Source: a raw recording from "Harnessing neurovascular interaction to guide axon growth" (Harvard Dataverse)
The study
The authors grow microvessels from human brain endothelial cells (hCMEC/D3, unlabelled) and GFP-labelled human brain vascular pericytes in a collagen/hyaluronan hydrogel inside a microfluidic device, and test their barrier function. No neurons or axons are described in this assay.

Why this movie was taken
It is one of several stage positions filmed in a barrier assay, in which 4-kDa FITC-dextran is perfused through the gel, outside the vessels, with or without thrombin. The file name says static (read as grown without flow) and names no thrombin; culture day is 5 according to the paper. One confocal plane, 488 nm fluorescence in grey: GFP (bright cells) and dextran (diffuse) share the channel, and places without dye look dark. 59 frames, 61.1 s apart, 0 to 59.0 min; 0.82 µm per pixel. Time 0 is the first frame; perfusion onset and pump rate are unrecorded. Smoothed and shrunk, with one fixed contrast and gamma 0.7; not registered, so gel or focus drift can move cells or take them out of the plane. Fields from one device may overlap, a field need not contain a lumen, and nobody chose this one for what it shows.

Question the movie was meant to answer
How does fluorescence inside any vessel lumens change relative to the surrounding gel during dextran perfusion?

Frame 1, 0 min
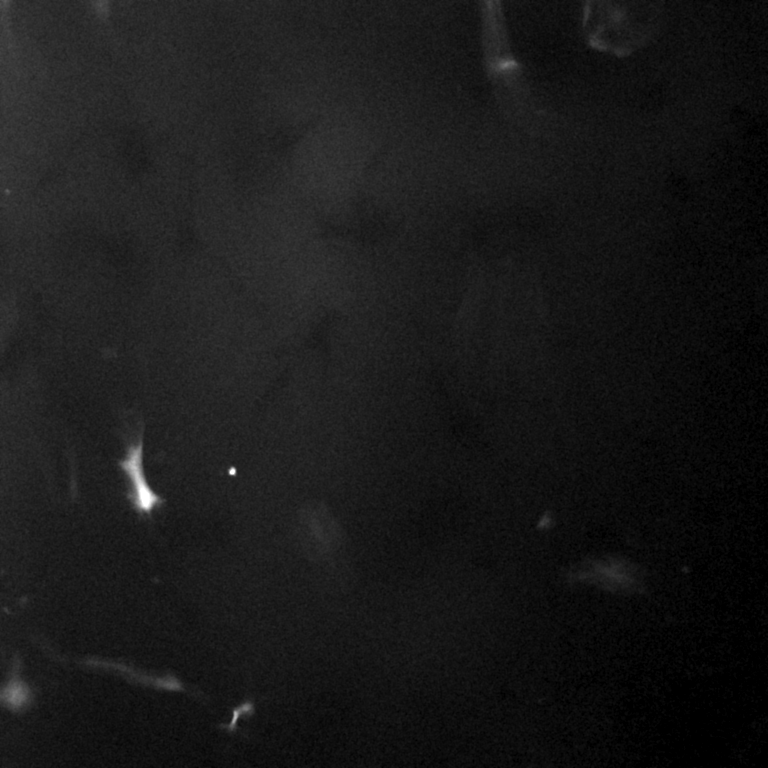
This is a small engineered model of the brain microvessel wall. Unlabelled hCMEC/D3 endothelial cells can assemble into tubes in the collagen/hyaluronan gel, and GFP-labelled pericytes can settle against them. In brain capillaries, endothelial tight junctions restrict passage between cells, and pericytes help maintain that barrier. Here the test runs from outside inward: 4-kDa FITC-dextran, small enough to move readily through gel, is delivered around the vessels. A sealed, perfusable lumen should stay darker than the gel, while a leaky one should fill towards the gel's level. Thrombin, which loosens endothelial junctions in other work, is not named for this file.

At this moment the gel holds little detectable dye. Its faint haze is slightly stronger on the side of the brightest pericyte and fades across the field, which could be early dextran, uneven illumination or background. The pericytes are sparse and mostly elongated, with one short, bright cell ending in a spread, ragged foot, as expected of cells gripping matrix or a vessel wall. Near the upper edge, GFP outlines a tapering strand and a rounded, dark-centred profile, possibly pericytes around a vessel. Several vague dark patches could be unlabelled endothelium, but without surrounding dye no lumen can be identified and barrier function cannot yet be judged.

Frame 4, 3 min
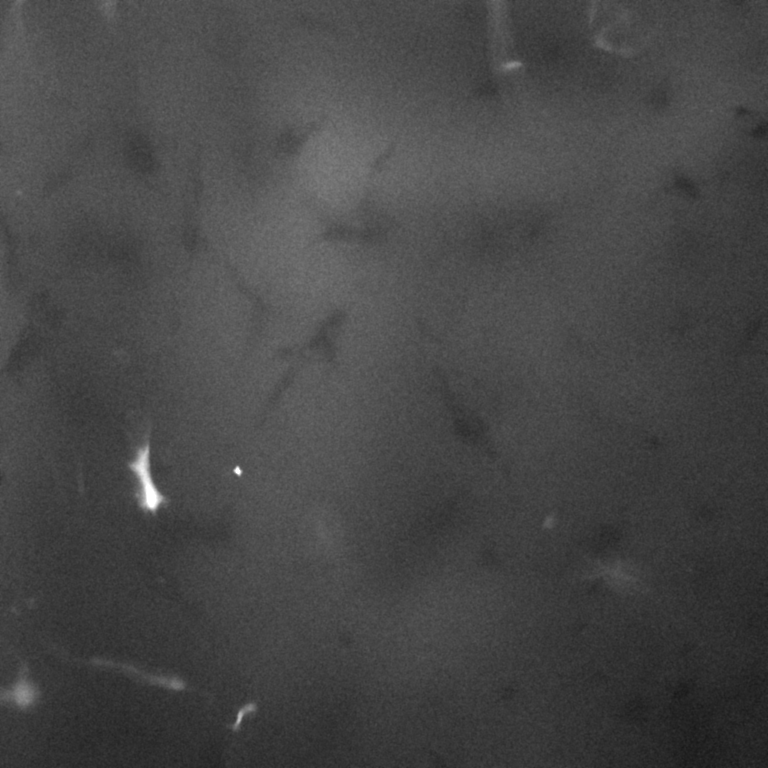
FITC-dextran is now spreading through the gel. The matrix brightens at every step over these three minutes, first more strongly on the side of the brightest pericyte and toward the upper middle, then across to the opposite side. This favours early dextran as at least part of the initial haze. With no sharp front, the dye probably arrives by a mix of flow through the pores and diffusion, perhaps also from above or below this plane.

The rising dye reveals cells by exclusion. Intact membranes keep dextran out, so the vague patches have become dark spindles and a branched shape with thin arms near the centre, probably unlabelled endothelial cells or slender cords. Darkness alone cannot separate a cell body from a sealed lumen. The rounded GFP-edged profile is not clearly darker inside than the nearby gel, so it offers no evidence of a barrier yet. The pericytes keep their shapes and shift together slightly, which is drift rather than migration.

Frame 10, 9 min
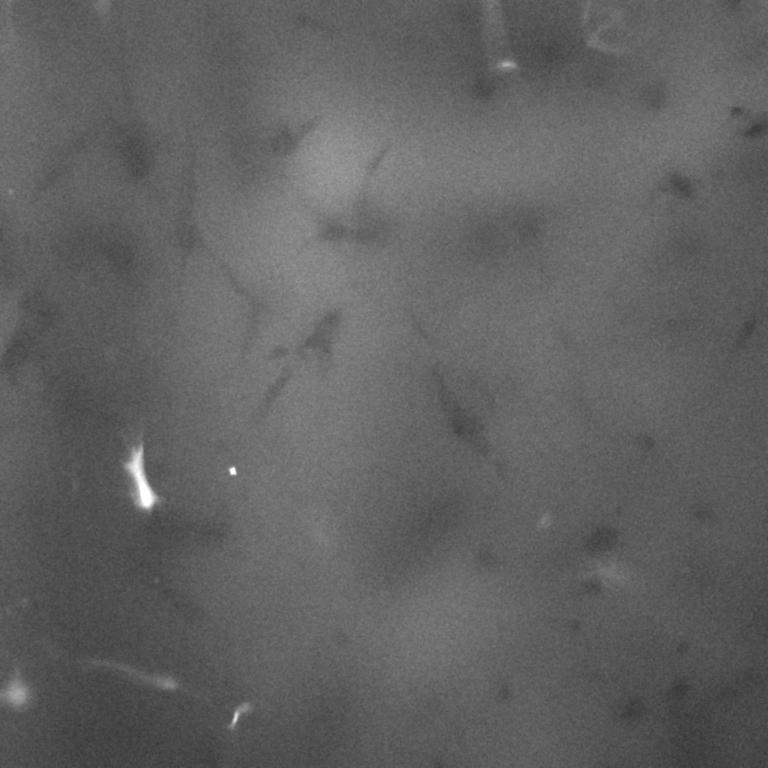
FITC-dextran keeps loading the gel, but the fast first phase ends abruptly. The matrix brightens steeply until about 4 min, then settles within a minute or two to a slower, almost constant rise that holds to 9 min. Another field of the same device slows at the same time, so this break probably reflects delivery to the whole device rather than cells here; the steadier rise fits continued exchange between the supply and the gel pores. Coverage is also evening out, because the far side that lagged earlier now gains most. The upper middle remains brightest and the side around the brightest pericyte is now comparatively dim. Uneven delivery, cells above or below the plane and uneven illumination could all contribute.

The unlabelled cells, probably endothelial, still exclude dextran and stand out better. One sends a thin process toward the central branched cell, without a clear junction, and small rounded bodies emerge on the far side as dye reaches them. These cells were being revealed rather than growing. Such slender shapes suggest single cells or immature cords; none shows a resolved wall and lumen. The GFP-edged profile's interior still resembles nearby gel, so barrier function remains untested here. The pericytes hold their shapes and drift together.

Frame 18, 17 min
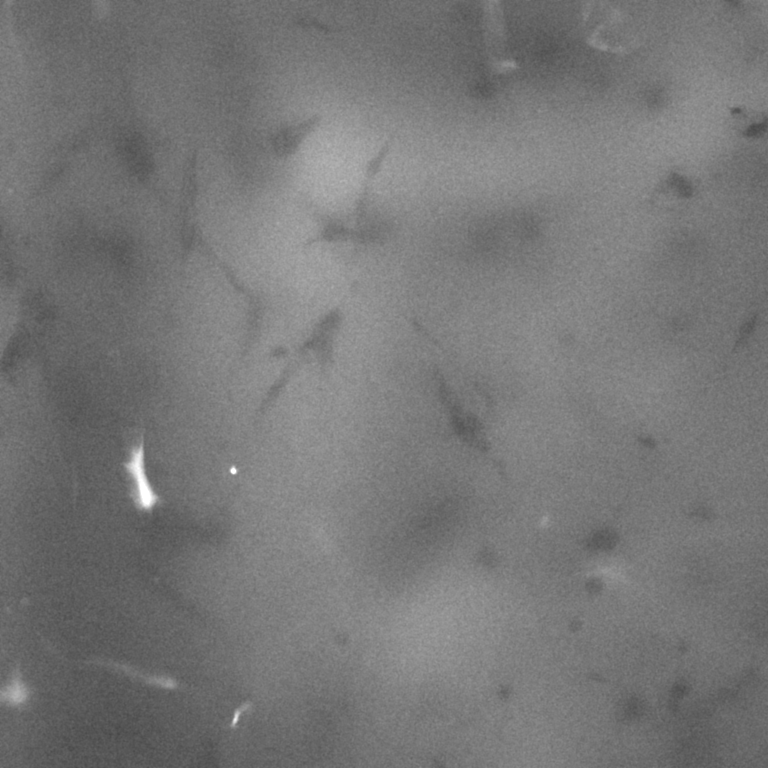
FITC-dextran is still loading the gel, at almost the same pace as between 5 and 9 min. The matrix brightens by about a third over these eight minutes, most clearly on the side away from the brightest pericyte, while the matrix around that pericyte gains less and stays dimmest. A 4-kDa dextran diffuses at about 1.5 × 10⁻⁶ cm²/s in water (PMC3821608), so diffusion alone would need tens of minutes to even out across a field roughly 0.6 mm wide. Diffusion, probably helped by some pore flow, fits this pace.

The unlabelled cells, probably endothelial, have not filled relative to the matrix. The branched cell, the spindles and the small rounded bodies stand out clearly, and the central spindle stays at about two-thirds of the signal of the gel beside it even as both brighten. That steady fraction is what intact membranes that exclude this hydrophilic sugar would give, with blurred light from gel above and below lifting both. Sharper thin processes may partly reflect focus drift; none clearly grows. The broad, blurred dark zones could be cells or vessels outside this plane. The GFP-edged profile still encloses no clearly darker space, so cell exclusion is shown here, but not a vessel barrier.

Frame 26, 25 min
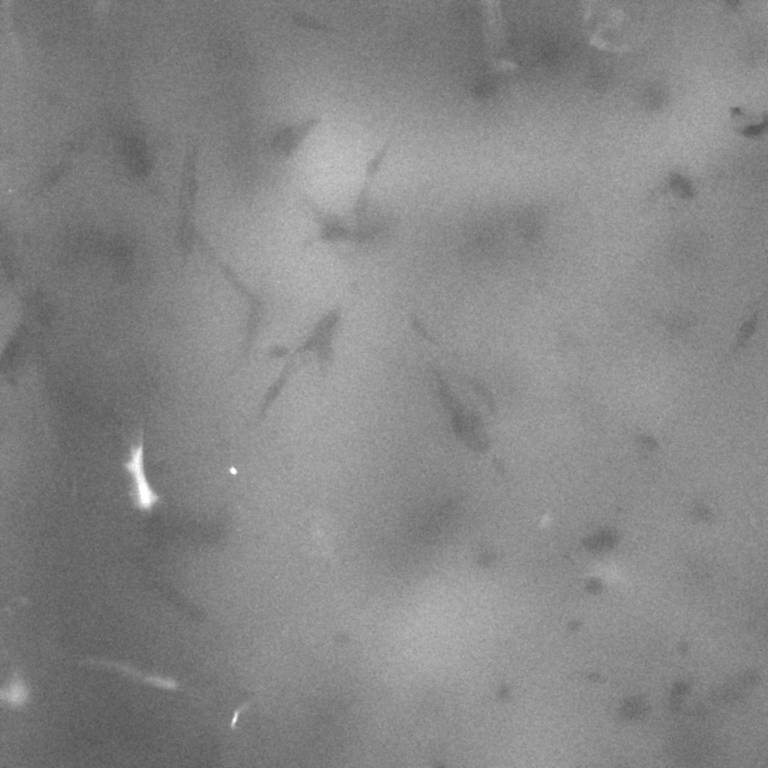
FITC-dextran is still entering the gel at an appreciable pace. The matrix brightens by about a fifth between 17 and 25 min, with the rate only about a fifth lower than over the previous eight minutes, and the gain is clearest around the small rounded bodies on the side away from the brightest pericyte. A slowly shrinking concentration difference between the supply and the gel pores would do this; the gel is not yet near balance. The dim side around the brightest pericyte and the brighter patches keep their places, which fresh diffusion alone should blur; out-of-plane cells excluding dye, or uneven illumination, probably help maintain them.

The unlabelled cells still exclude dextran, so most membranes appear intact. A curved process beside the large central spindle borders a strip about as bright as the gel. That could be a dye-filled space, but matrix between two cell arms is likelier, because no wall closes the strip off. The GFP-edged profile's interior has brightened in step with nearby gel, so no sealed lumen can be scored. The pericytes neither contract nor extend visibly; the fainter ones lose contrast, at least partly because dextran raises the background in their channel.

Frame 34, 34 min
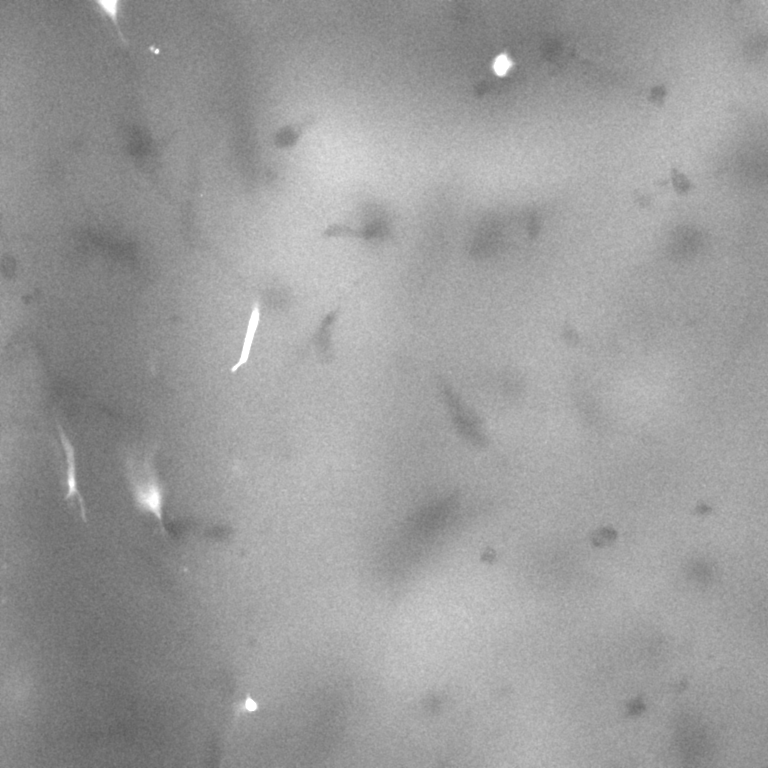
The imaging plane jumps to another depth between 26 and 28 min, so this interval shows different slices of the culture, not a cellular response. Another field of the same device jumps within the same minutes, which points to the stage or device rather than to cells here. Several pericytes, including a slender rod-like one, a thin forked one and a compact rounded one, appear together within about two minutes, and the thin endothelial processes vanish just as abruptly. Pericytes cannot migrate or reshape that fast. The brightest pericyte is now cut where it tapers into a fine process beside a dark, probably endothelial body. Contact is possible but not resolved.

The gel looks brighter after the jump, and depth confounds that step. Within the new slice, however, it brightens by a further 8% or so from 28 to 34 min, about the pace seen just before the jump, so dextran is still loading and is not yet in balance with its supply. The rod-like pericyte brightens and appears to lengthen from about 50 to 59 µm while the branched cell fades; together these probably reflect further slow drift rather than outgrowth.

The GFP-edged profile has left the plane. A few small rounded bodies show paler centres, which could be dye-filled spaces, dying cells or optical effects; no perfusable lumen can be scored.

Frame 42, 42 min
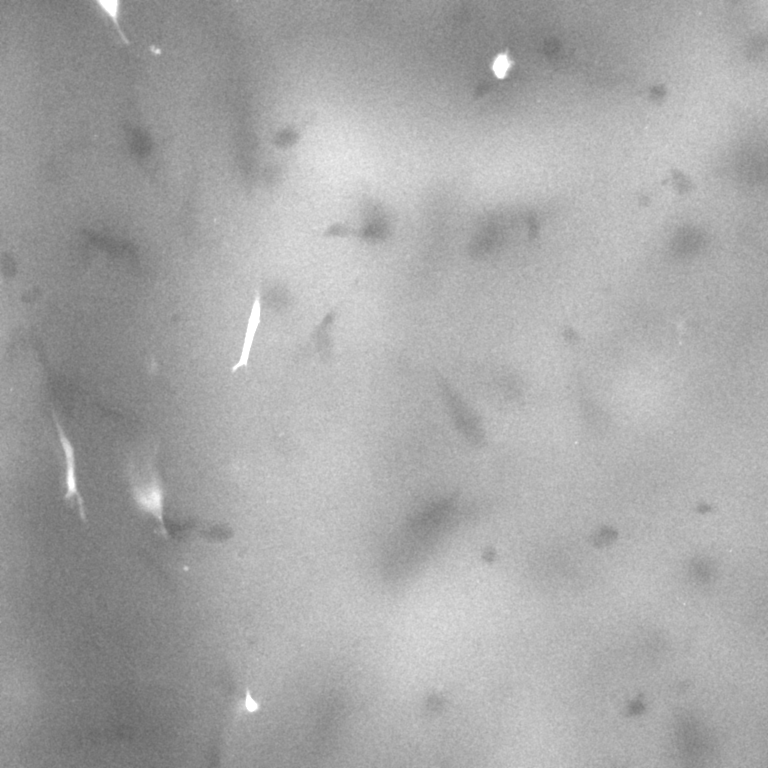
FITC-dextran is still loading this slice. The gel brightens by about a tenth over these eight minutes, at nearly the pace seen just after the depth jump on average, though the rise eases toward the end. The dimmer zone around the pericytes persists at much the same fraction of the brighter matrix. A difference that keeps its proportion while both sides gain dye is more easily explained by out-of-plane cells excluding dye, or by uneven illumination, than by one side merely waiting to fill.

The pericytes show no convincing contraction or migration. The rod-like, forked and upper-edge cells gain slightly longer fine ends, a few micrometres in the rod-like one, while the ragged pericyte beside the paired dark bodies fades. Such gradual, scattered changes fit slow focus drift better than coordinated outgrowth, although small extensions cannot be excluded. The ragged pericyte's fine process still ends beside the dark, probably endothelial body, so they lie close, but contact remains unresolved.

In the clearest small rounded body, the paler centre stays at about four-fifths of the gel's signal while the darker lobes around it soften, so it neither fills nor empties. The paired dark bodies and the broad diagonal dark zone keep their contrast with the gel, as dye exclusion predicts, while the central spindle pales slightly, probably as it leaves focus. None of this tests a vessel wall.

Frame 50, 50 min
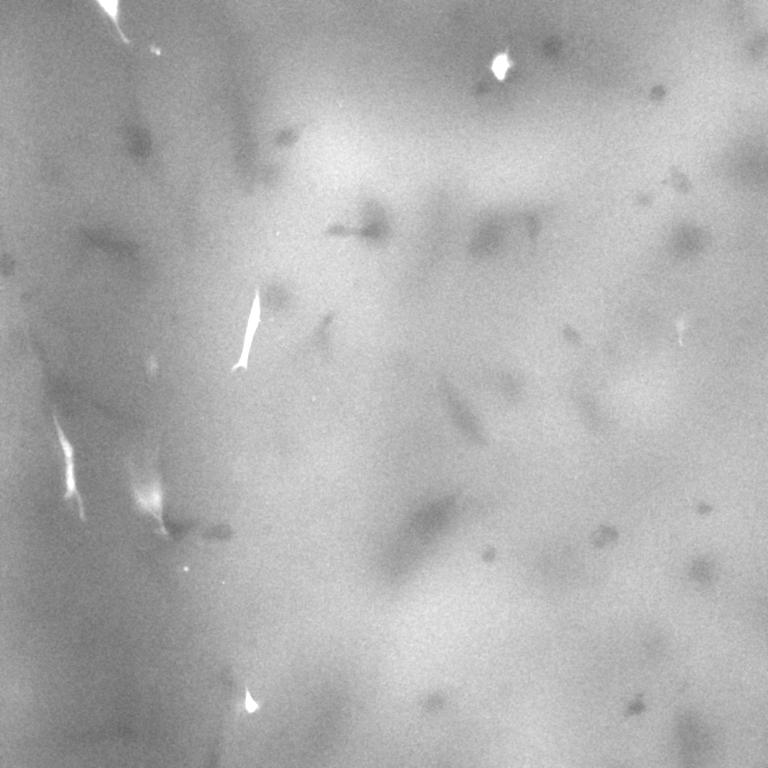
The dextran-loaded gel is still gaining dye, but the rise is now clearly slowing. The matrix brightens by about 6% between 42 and 50 min, at roughly three-fifths of the previous pace, and the dim zone around the pericytes keeps its place. The pore fluid is therefore probably approaching the supply level without having reached it.

A faint GFP-positive cell or process, probably from a pericyte, gradually emerges on the side away from the main pericyte group. Meanwhile, the forked unlabelled cell beside the rod-like pericyte fades into the gel and the ragged pericyte's blurred body dims slightly. These scattered changes again suggest slow focus drift. The established pericytes neither contract nor migrate visibly.

One small rounded body keeps a pale centre between darker lobes, slowly losing contrast. It is only about 20–25 µm across, and could be a cell pair or cluster, a dying cell or a tiny dye-filled space. Without a resolved endothelial wall or connected lumen, its interior cannot report barrier function. The larger unlabelled cells still exclude dextran.

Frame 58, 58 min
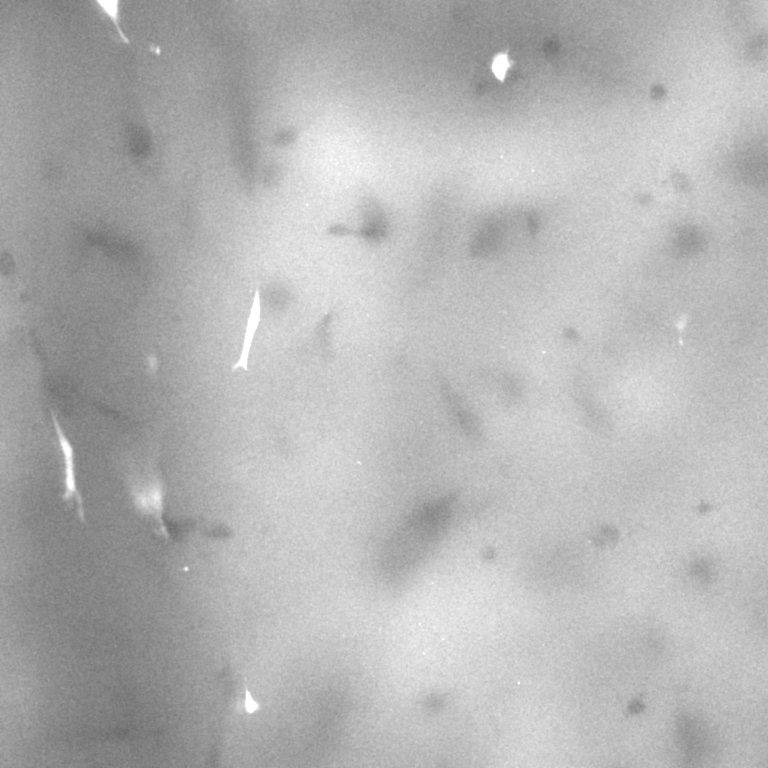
FITC-dextran has not settled: the gel keeps brightening, slowly and steadily. The matrix gains about another 5% between 50 and 58 min, well above frame-to-frame flicker, at about half the pace of the 34–42 min period and with no sign of stopping. The dim zone around the pericytes persists. Pore fluid is probably nearing the supply level, but this slice shows no plateau; drift in focus or in light output could contribute to so small a rise.

The pericytes hold their lengths and positions, with no sign of contraction or migration; the rod-like one stays near 65 µm. The faint GFP-positive process sharpens into a small head and tail while the central spindle and the pale-centred body soften a little, which is most simply slow focus drift. The body's pale centre is still present and has not reached the gel's brightness.

The larger unlabelled cells, probably endothelial, remain darker than the gel after nearly an hour, so most membranes are probably intact. The paired dark bodies and the broad diagonal zone hold their contrast; the spindle's slow paling could hide some dye uptake, but focus explains it more simply. Exclusion is a property of single cells, not of a vessel wall. With no resolved lumen, and a depth jump at 26–28 min, this field shows gel loading and cell exclusion but cannot say whether the barrier is tight or leaky.

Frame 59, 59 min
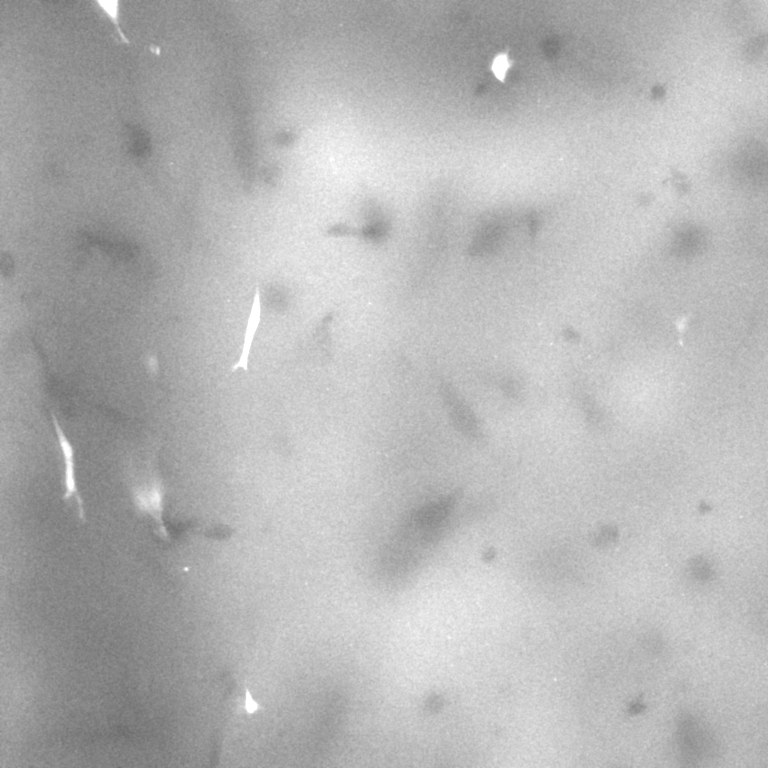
The cells do not visibly change in this last minute. The gel's gain of about half a percent is too small to judge by eye, but it matches the slow rise of the preceding minutes, so the movie ends with dextran still creeping upward rather than at a plateau. The pericytes keep their shapes and positions.

The unlabelled cells, probably endothelial, remain dark against the dye, and the central spindle is no sharper or darker than a minute before. One minute would add little dye to intact cells, which are expected to take up dextran only slowly by endocytosis.

The movie ends without a resolved endothelial wall and lumen, so the lumen-to-gel comparison cannot be made here. The persistent dark cells show exclusion by individual cells or compact cords, not whether junctions between endothelial cells are tight.

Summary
In this brain-microvessel model, unlabelled endothelial cells can form tubes, GFP-labelled pericytes can support them, and FITC-dextran outside tests how well endothelial junctions seal a lumen. At 0 min the gel held little detectable dye. Dextran entered fast and unevenly for about 4 min, then the rise dropped sharply to a slower, nearly steady pace that eased only a little by 25 min, probably through diffusion and some pore flow. The incoming dye revealed unlabelled cells, probably endothelial, as dark spindles, branched shapes and small bodies, because intact membranes exclude this sugar.

Between 26 and 28 min the imaging plane jumped in depth, as did another field of the same device, replacing several cells and breaking the brightness record. In the new slice the gel brightened by about another third from 28 to 59 min. The rise slowed after about 42 min but never levelled off. The larger unlabelled cells still excluded dye. Pericytes showed no convincing contraction or migration; small changes fit focus drift. The movie shows gel loading and cellular exclusion, without a resolved vessel.

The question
This movie does not answer the question. No endothelial wall enclosing a lumen can be recognised, so there is no lumen-to-gel change to measure. The 0, 9 and 25 min frames show the gel filling; those at 34, 50 and 59 min show it still gaining dye, ever more slowly, while cells stay dark. That darkness reflects individual cells or compact cords, not sealed junctions, and even the sharpest spindle kept about two-thirds of the gel's signal, probably from blurred light above and below, so darkness is a blunt measure here. The interior of the GFP-edged profile brightened in step with nearby gel from 0 to 26 min. Without a visible wall this could be a leaky lumen, matrix or blurred cells, and it left the plane at 26–28 min. Neither a tight nor a leaky barrier can be inferred.

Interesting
1. Bright and dim gel zones persist from 9 to 59 min, even across the depth jump. They could reflect matrix density, thick cell or device structures above or below, or uneven illumination. The dim side near the pericytes fell from about 0.6 to 0.5 of the central matrix, which fixed uneven illumination alone would not cause, although dye arriving first on that side might. I am confident they persist, but not why. Flat-field correction, a cell-free gel, z-stacks and photobleaching recovery would separate these.

2. The unlabelled cells look isolated or cord-like, and most pericytes lie apart from them. Network assembly may be incomplete here without flow, although one plane easily misses connections and another static field in the dataset shows a larger, tube-like outline. My confidence is low. CD31 and collagen IV staining in z-stacks, with flow-grown cultures for comparison, would test it.

3. One ragged pericyte's fine process ends beside paired dark bodies from 34 to 59 min. It may be an early pericyte–endothelial contact, which in brain vessels is made through N-cadherin (PMC12255523). I am fairly sure they are close in this plane, but unsure of contact or the dark bodies' identity. Labelled endothelium, higher-resolution z-stacks and N-cadherin staining would test it.

